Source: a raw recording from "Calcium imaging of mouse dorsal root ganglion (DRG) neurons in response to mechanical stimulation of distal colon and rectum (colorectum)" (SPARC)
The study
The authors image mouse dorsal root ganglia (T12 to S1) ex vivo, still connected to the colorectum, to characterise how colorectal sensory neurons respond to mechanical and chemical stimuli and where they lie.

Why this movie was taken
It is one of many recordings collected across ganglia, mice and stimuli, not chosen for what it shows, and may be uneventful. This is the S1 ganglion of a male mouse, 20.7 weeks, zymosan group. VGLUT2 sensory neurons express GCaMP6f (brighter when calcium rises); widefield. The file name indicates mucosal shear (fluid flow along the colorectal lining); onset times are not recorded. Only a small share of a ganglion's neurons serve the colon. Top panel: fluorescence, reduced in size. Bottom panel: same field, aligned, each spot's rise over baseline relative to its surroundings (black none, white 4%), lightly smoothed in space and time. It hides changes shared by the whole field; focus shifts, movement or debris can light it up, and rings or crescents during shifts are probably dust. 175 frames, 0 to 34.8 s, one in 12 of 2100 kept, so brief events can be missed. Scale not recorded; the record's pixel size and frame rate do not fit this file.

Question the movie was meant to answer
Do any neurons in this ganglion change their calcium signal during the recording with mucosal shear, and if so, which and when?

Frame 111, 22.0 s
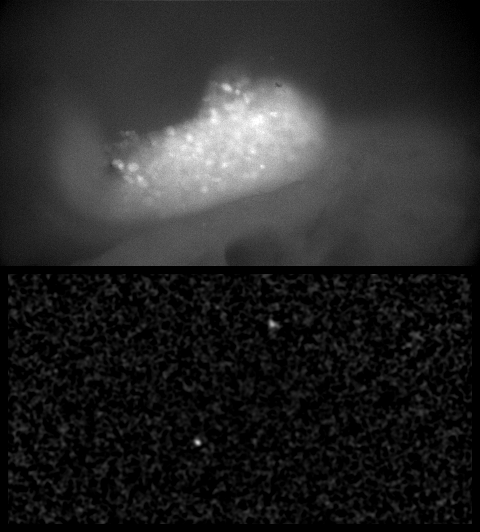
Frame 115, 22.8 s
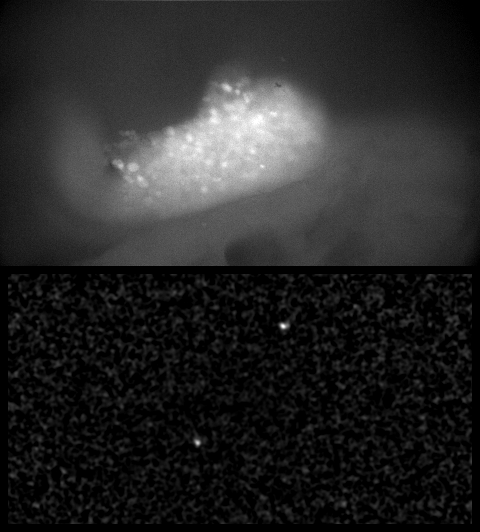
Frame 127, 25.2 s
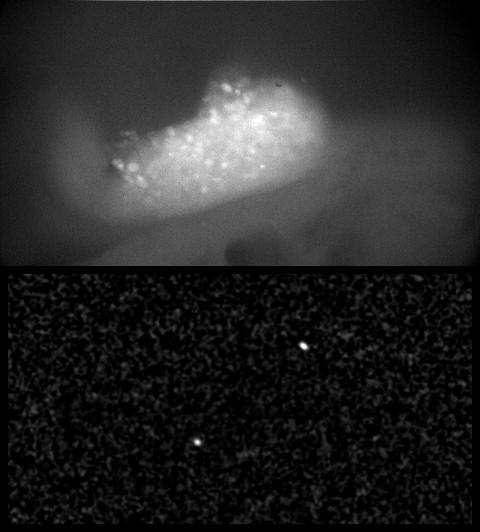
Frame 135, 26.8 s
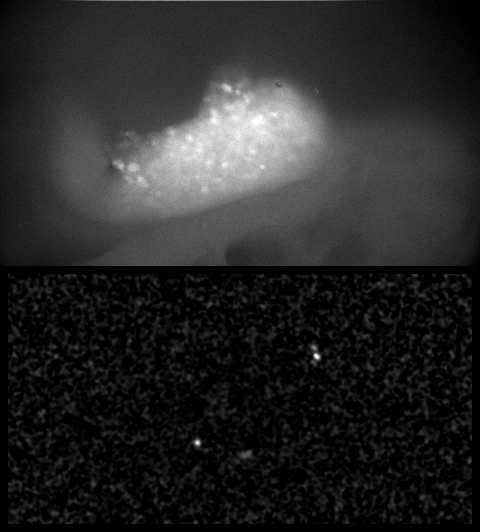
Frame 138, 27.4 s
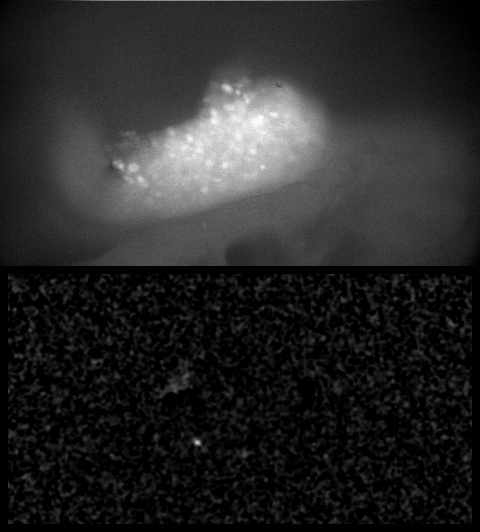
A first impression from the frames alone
One S1 neuron ramps up over seconds and declines over nearly ten, out of step with the probable flow period. Seen: a compact spot at a fixed place climbs from about 20.0 s, is about 4% above its surroundings at 23 to 26 s, falls to about 2 to 2.5% at 28 to 31 s with a small recovery near 31 s, and is near 1% at the end. Its fall begins before the tissue slides back at 26.6 s and continues well after. Known: GCaMP6f in these somata clears within 1 to 2 s after a spike (PMC6513768), so the slow fall needs continuing calcium entry or release. Inference: firing that builds and thins gradually, as in a delayed shear effect, after-discharge or ongoing firing in a sensitised afferent, or a slow calcium process without spikes. By the earlier notes, the same site rises in another shear recording of this ganglion but ends while the tissue is still displaced, so the timing is not locked to the displacement.

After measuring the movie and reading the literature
A sacral sensory neuron active in slow episodes
One probable nerve cell in a mouse sacral ganglion brightens and dims over many seconds in three of the four recordings opened, at different delays after the probable start of fluid flow, and in one of them it is already bright before any visible tissue movement.

What could not be tested comes first. There is no unstimulated or saline recording in what I opened, no logged flow, no known recording order and no conduction block, so a spontaneous origin is an inference.

The first reader's spot is real: one soma-sized site in one ganglion. It rises from about 20 s, reaches 5.7% at 23-25 s, and declines to about 2% with a small recovery at 30-31 s. It outranks every other position when each picks its own best window (1 of 2259). A counter-measurement is that slow drift, shift and focus correlate with this trace (72% of variance), yet after removing them the site still ranks first, and residual motion is too small to matter. The rise is in the raw spot while its ring falls, so the derived panel did not create it.

The same place is active in 2 of 3 other recordings of this ganglion, with centres agreeing to 0.2 pixel; it is not active in Lyr2 distension. In the second shear trial the tissue shifts at nearly the same times, but the episode runs from about 10 to 19 s and ends with a time constant near 1 s while tissue is still displaced. This cell can therefore clear quickly, so the roughly 11 s decline in the main movie needs a thinning calcium supply, as the first reader argued and as published kinetics suggest. Against independence from flow, both shear episodes start while tissue is displaced, which random timing would give about 39% of the time.

In one distension recording the site is bright before visible movement, drops at 20-21.6 s to nearly its quiet level in the main movie, then rises again. This pre-movement brightness survives selection and regression tests. It rests on one recording and could follow an earlier unrecorded stimulus.

I conclude that the observation is confirmed; that continuing calcium supply and lack of a fixed delay are supported in 2 of 2 shear trials; and that ongoing activity in bouts is the likeliest cause (about 0.6), with a variable shear response next. Firing itself is unseen: residual noise does not rise during the episode.

Ongoing firing of S1/L6 neurons in colitis is known in rats, and activity-raised resting GCaMP signal in inflamed mice is known too. In passages searched, the method paper describes evoked transients and a 0.3-5 Hz filter that would tend to remove such slow events. A sustained rise also occurs in another cell of an L6 movie. What remains new is small: a slow bout pattern in one cell, and a caution that a single trial could label it shear-responsive.

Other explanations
1. Delayed or variable shear response or after-discharge, 0.27. For: 2 of 2 shear episodes begin during displacement. Against: delays of 15 and 5.5 s, one episode ends 7 s before release and the other outlasts it by 8 s, and pre-movement brightness in 1 of 2 distension recordings.
2. Distension-modulated afferent, about 0.12, compatible with 1. For: bright at 22-31 s in Lyr1 distension. Against: bright before distension, not seen in Lyr2 distension (perhaps another focal plane), and its 18-20, 21.8 and 32 s changes do not match the main displacement steps. Pressure was not recorded.
3. Slow calcium process without spikes, about 0.1. For: smooth course, no resolved spikes. Against: 1 s offset in Lyr2 and the brief 18 s event. Glia are unlikely given VGLUT2-Cre.
4. Debris settling, 0.02. Debris drifts elsewhere and streaks pass nearby; but centres agree to 0.2 px in three recordings.
5. Motion, focus or surround, below 0.02 in the main movie; a larger worry in the other recordings: in Lyr2 shear the raw site ranks only 3 of 2259 (1 after regression), and in the 5 s census it is third in Lyr2 shear and Lyr1 distension, behind spots that follow displacement.
Probabilities are my judgement and overlap.

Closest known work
Nearest: PMC7811974 (opened, passages): rat colitis, in vivo recording of L6/S1 DRG C-nociceptors; spontaneous activity averaging 0.33 Hz in colitis, none in normal rats. Same: S1, ongoing activity, inflamed-gut setting. Differs: spikes not calcium, rat, defined as continuous for 3 min. Left as new: only a slow bout pattern in one cell of one mouse.
PMC11017743 (opened, passages): in vivo GCaMP6s mouse L4 DRG; lidocaine reveals the true baseline of spontaneously active neurons. Same: ongoing activity lifts resting signal. Differs: paw and joint inflammation, slower indicator, pharmacological proof, absent here.
PMC6513768 (opened, passages): same group and preparation; single spikes above 3%, return in 1-2 s, summation above 0.5 Hz. Supports the kinetic premise.
PMC7991386 (opened, passages): method paper.
PMC6529466 (opened, passages): spontaneous activity after nerve cut, GCaMP6s.
PMC12140901 (opened, passages): clustered firing after nerve injury; here one isolated cell.

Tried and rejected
- Could processing create it? The panel's alignment, local-surround subtraction and smoothing could not: the rise is in the raw top-panel spot while its ring falls. Keeping 1 frame in 12 could hide spikes and alias fast bursts, but an episode spanning some 70 consecutive kept frames is not made that way. The excerpt hides activity before and after 35 s, so whether the cell was active before the main movie is unknown.
- Motion, gradient, surround: rejected.
- Camera-fixed artefact: same pixel in 20200602, maximum 2 s mean 0.47%.
- Settling debris: rejected by the common centre.
- Lyr1 and Lyr2 shear as one trial at two planes: inferred unlikely (different displacement size, extra step at 6.4 s); jitter correlation inconclusive.
- Single-spike steps: residual sd 0.68 in the episode, 0.66 at baseline, no extra fast signal. A limit, and neutral to negative for the firing reading.
- Positive control: the same trace routine finds three fast transients in a nearby cell (x 206, y 183) in Lyr2 distension.
- Slow-event census, 6 movies: site first in the main movie (4.78, next 1.55) but third in Lyr2 shear and Lyr1 distension; a cell in the L6 shear movie has a larger sustained rise (about 8-28 s, 11.2), not tested further.

